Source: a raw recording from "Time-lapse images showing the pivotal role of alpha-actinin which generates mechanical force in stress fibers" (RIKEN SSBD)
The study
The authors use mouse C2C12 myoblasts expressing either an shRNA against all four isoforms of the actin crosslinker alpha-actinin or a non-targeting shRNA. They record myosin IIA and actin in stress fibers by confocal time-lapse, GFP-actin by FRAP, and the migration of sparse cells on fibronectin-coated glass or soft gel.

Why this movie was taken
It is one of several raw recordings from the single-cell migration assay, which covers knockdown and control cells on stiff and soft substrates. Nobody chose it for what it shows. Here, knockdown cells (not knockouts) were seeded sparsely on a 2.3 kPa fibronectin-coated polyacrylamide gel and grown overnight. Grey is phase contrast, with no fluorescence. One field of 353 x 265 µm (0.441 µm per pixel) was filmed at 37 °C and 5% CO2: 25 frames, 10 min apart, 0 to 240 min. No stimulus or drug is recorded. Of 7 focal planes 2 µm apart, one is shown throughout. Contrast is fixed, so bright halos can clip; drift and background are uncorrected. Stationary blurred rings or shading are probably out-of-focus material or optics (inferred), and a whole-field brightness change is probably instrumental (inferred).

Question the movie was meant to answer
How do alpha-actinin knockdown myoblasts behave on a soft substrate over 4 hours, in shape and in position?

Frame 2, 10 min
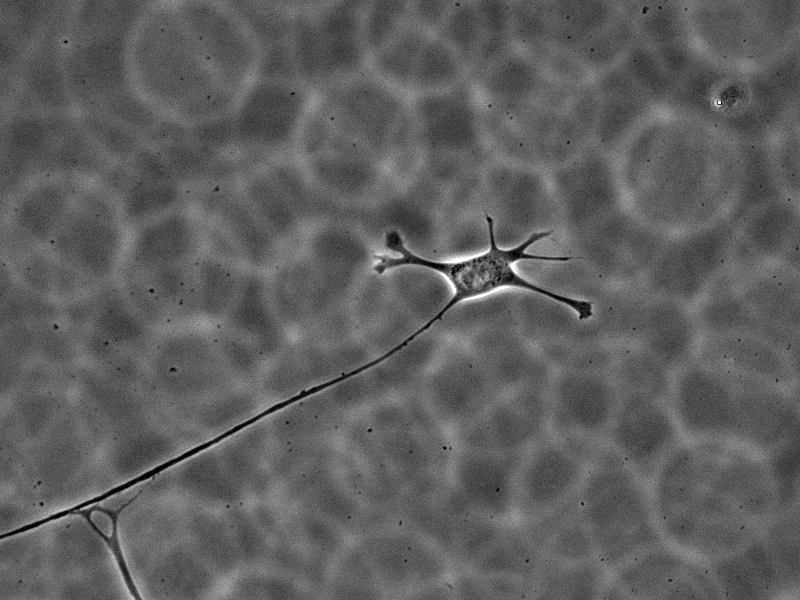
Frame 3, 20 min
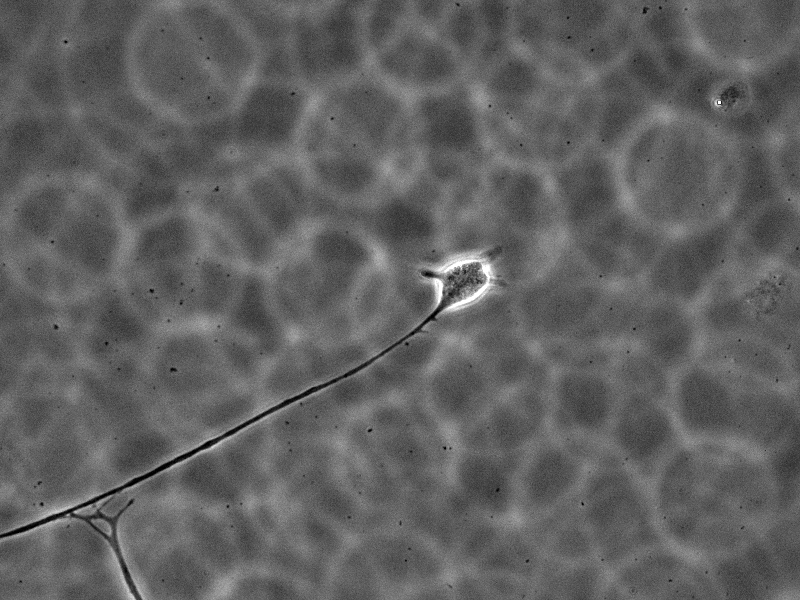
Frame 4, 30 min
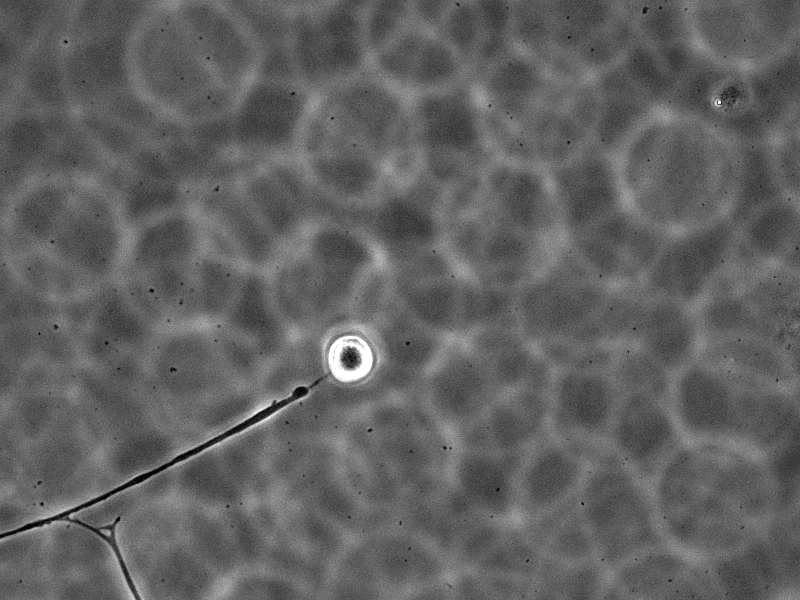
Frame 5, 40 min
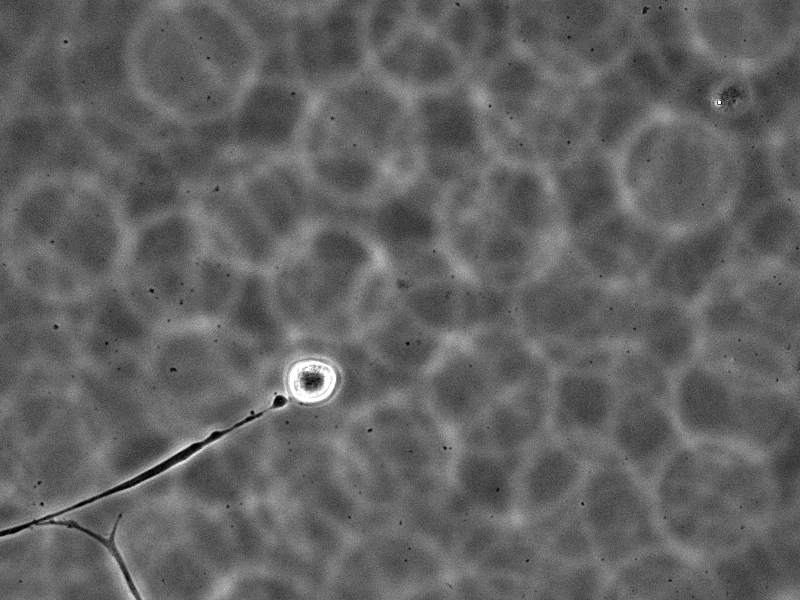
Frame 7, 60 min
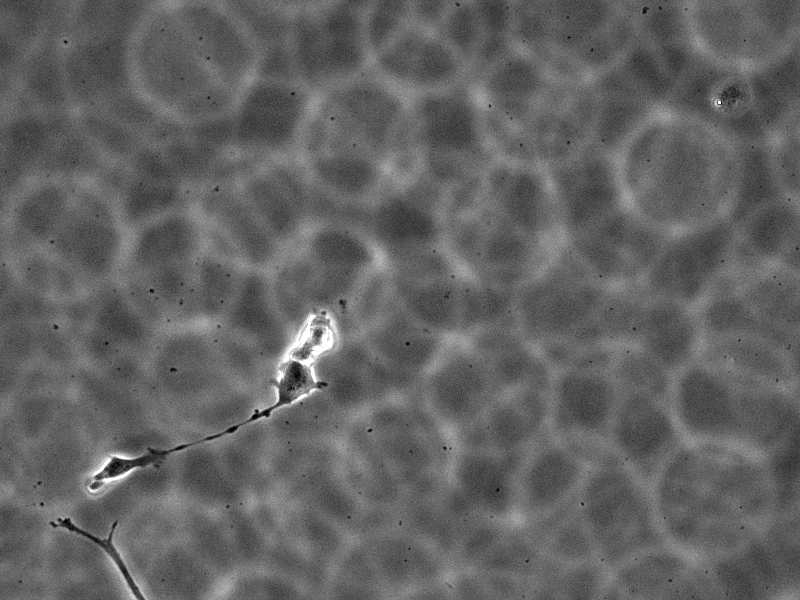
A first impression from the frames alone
A rounding, probably mitotic cell is towed about 90 µm along its own retained process, then stops just before it cleaves. Seen: the body shifts slightly by 20 min, jumps about 60 µm by 30 min, moves about 19 µm more by 40 min, and is essentially still from 40 to 50 min, when it becomes lobed. It has no protrusions during the move. Known: mitotic cells usually stay where they were because retraction fibres and residual integrin adhesions hold them. Outer radial glia are an exception, because their soma jumps along its process before division. Inference: when all adhesions but one long tail are lost, a myoblast may show a similar pre-division soma jump, driven by elastic recoil and myosin II. Soft gel and weak crosslinking may favour it, but this is one cell, and the one control division described moved only about 14 µm.

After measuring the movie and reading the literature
Dividing muscle precursor slides along its own tail
In one of the two cell divisions seen, a mouse muscle precursor that had let go everywhere except at one long thin tail slid about 90 micrometres along that tail's path in roughly 30 minutes before splitting in two; the tail probably pulled it, but the pull was not tested.

What could not be tested comes first: no cut tail, myosin block, DNA label or view of the tail's far anchor, and only one control division. The claim is therefore about one cell, 1 of 2 divisions seen.

The movement itself is real. The myoblast begins with short arms and one tail more than 200 µm long that leaves the field. Between 10 and 20 min its nucleus loses its outline and the arms are withdrawn; by 30 min it is a bright sphere. Its centre then lies 58.6 µm further toward the tail's off-field side, and 22.5 µm further again at 40 min; by 50 min it has almost stopped (3.0 µm) and is lobed. Net shift is 91.5 µm, within 8 µm of the old tail path, with negligible drift. Two nucleated daughters follow, so mitosis is well supported. Showing one focal plane of seven cannot create this shift, though it may distort apparent thread and tail widths.

What moved it is inferred. After the jump the body hangs on a thin thread leading to a bulb and a thickened stretch of tail. That thickening runs away from the body, from about 110-150 to 70-90 to 20-40 µm along the axis, and continues after the body stops and the thread has beaded. This fits a stretched tail recoiling and dragging the body until the link fails. But between 30 and 40 min the body moved 22.5 µm and the bulb only about 10, so the body closed on it; the tail also retracts once the body is still, so recoil does not prove a pull. Reeling in, or a fluid push on a loosened cell, stay open. 'Stops just before it cleaves' may only mean that the link gave way.

The five other movies held one clear division, in a control cell. It moved toward its single retained process (2 of 2) but only 14.5 µm, with a shorter tail. A knockdown tail piece shortened by itself, 56.7 to 9.1 µm, over 70 min, much more slowly than the jump. A long-tailed knockdown cell in interphase was not pulled back. Nothing here ties the jump to alpha-actinin depletion.

The source paper was not available; a review by its likely authors (PMC11347286) describes no such division in the passages read. The nearest known result opened is the jump-and-divide behaviour of outer radial glia (PMC7467727), followed by greater mitotic retraction of elongated cells (PMC7619237) and loss of the mother's footprint when retraction fibres are severed (PMC7614879). What is left as new is one example in a myoblast; searching was limited. Cutting the tail at rounding, in length-matched knockdown and control cells, would settle it.

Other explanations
1) Active jump like outer radial glia, or the body reeling in its tail (about 20%). For: one process, jump, then division; the body closes on the bulb in frames 4-5. Against: tail contents recoil away from the body and the thread beads; no myosin or ROCK test. Overlaps with the main explanation.
2) Fluid push on a loosened, tethered cell (about 15%). For: loose debris drifts in the field, the round cell is weakly held, path hidden by 10 min sampling, body up to 8 µm off the old path. Against: motion is toward the tail's off-field side, where a push should slacken or buckle the tail, and none is seen in frames 4-5.
3) Ordinary recentring of an elongated cell as it rounds: part of the main explanation; the control division fits it.
4) Knockdown-specific effect: not supported; the control moved in the same direction, tails are not length-matched, and there is one division per genotype. Lower traction in the knockdown makes it possible, not shown.
5) Drift, splice or a different cell: rejected (tail continuity).
6) Non-mitotic detachment or death: rejected, two nucleated daughters follow.
7) Plane selection and clipping: one of 7 planes is shown throughout, with no averaging or projection. This cannot move a body 90 µm sideways, but it can clip halos and alter the apparent width of the thread, bulb and tail if they lie out of focus. The tail-width evidence is therefore weaker than the displacement.

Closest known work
Nearest opened: PMC7467727 (passages): outer radial glia 'jump and divide', the body moving rapidly along its basal process before mitosis, also in dissociated culture; the text attributes the jump to Rho-ROCK and myosin II, citing Ostrem 2014 (not opened). Same: body moves along one long process, then divides. Differs: neural stem cell, characteristic behaviour; here one myoblast on gel, with tail recoil and resorption. What is left as new: one example in a myoblast.
PMC7619237 (passages): among cells in vitro that round, highly elongated ones underwent greater retraction in mitosis. Same: length and retraction. Differs: no body displacement in passages read.
PMC7614879 (passages): Ras-driven contractility severs retraction fibres and daughters leave the mother's footprint. Same: lost anchors displace the division. Differs: no towing by a retained tail in passages read.
PMC9106588 (abstract only): adhesion disassembly at mitotic entry, the release step assumed here.
PMC11347286 (passages): lower traction after alpha-actinin loss; no such division.

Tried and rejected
Drift and repeated/spliced frames. Tail mass budget by summed darkness: distal 12455 -> 14005 (+12%), proximal 6866 -> 2243 from frame 3 to 4; phase darkness is not mass and the budget does not balance, so it is not used as support. Detached tail length: the earlier 92 µm value (frame 14) touched the edge of the search box and the piece still seemed joined to its cell, so I use only 56.7 -> 9.1 µm, frames 17-24. Bright-object detector on all six movies finds the known divisions in the main movie and in control 0204_10. A bright object in control 0207_1 crawls over another cell with no clear cleavage and is not scored. A control cell in that movie moves toward its tail side with lamellipodia and clear nucleoli: ordinary migration. A knockdown cell with a long tail in 0204_7 keeps crawling away from its tail in interphase without being pulled back, so a long tail alone does not produce the jump.

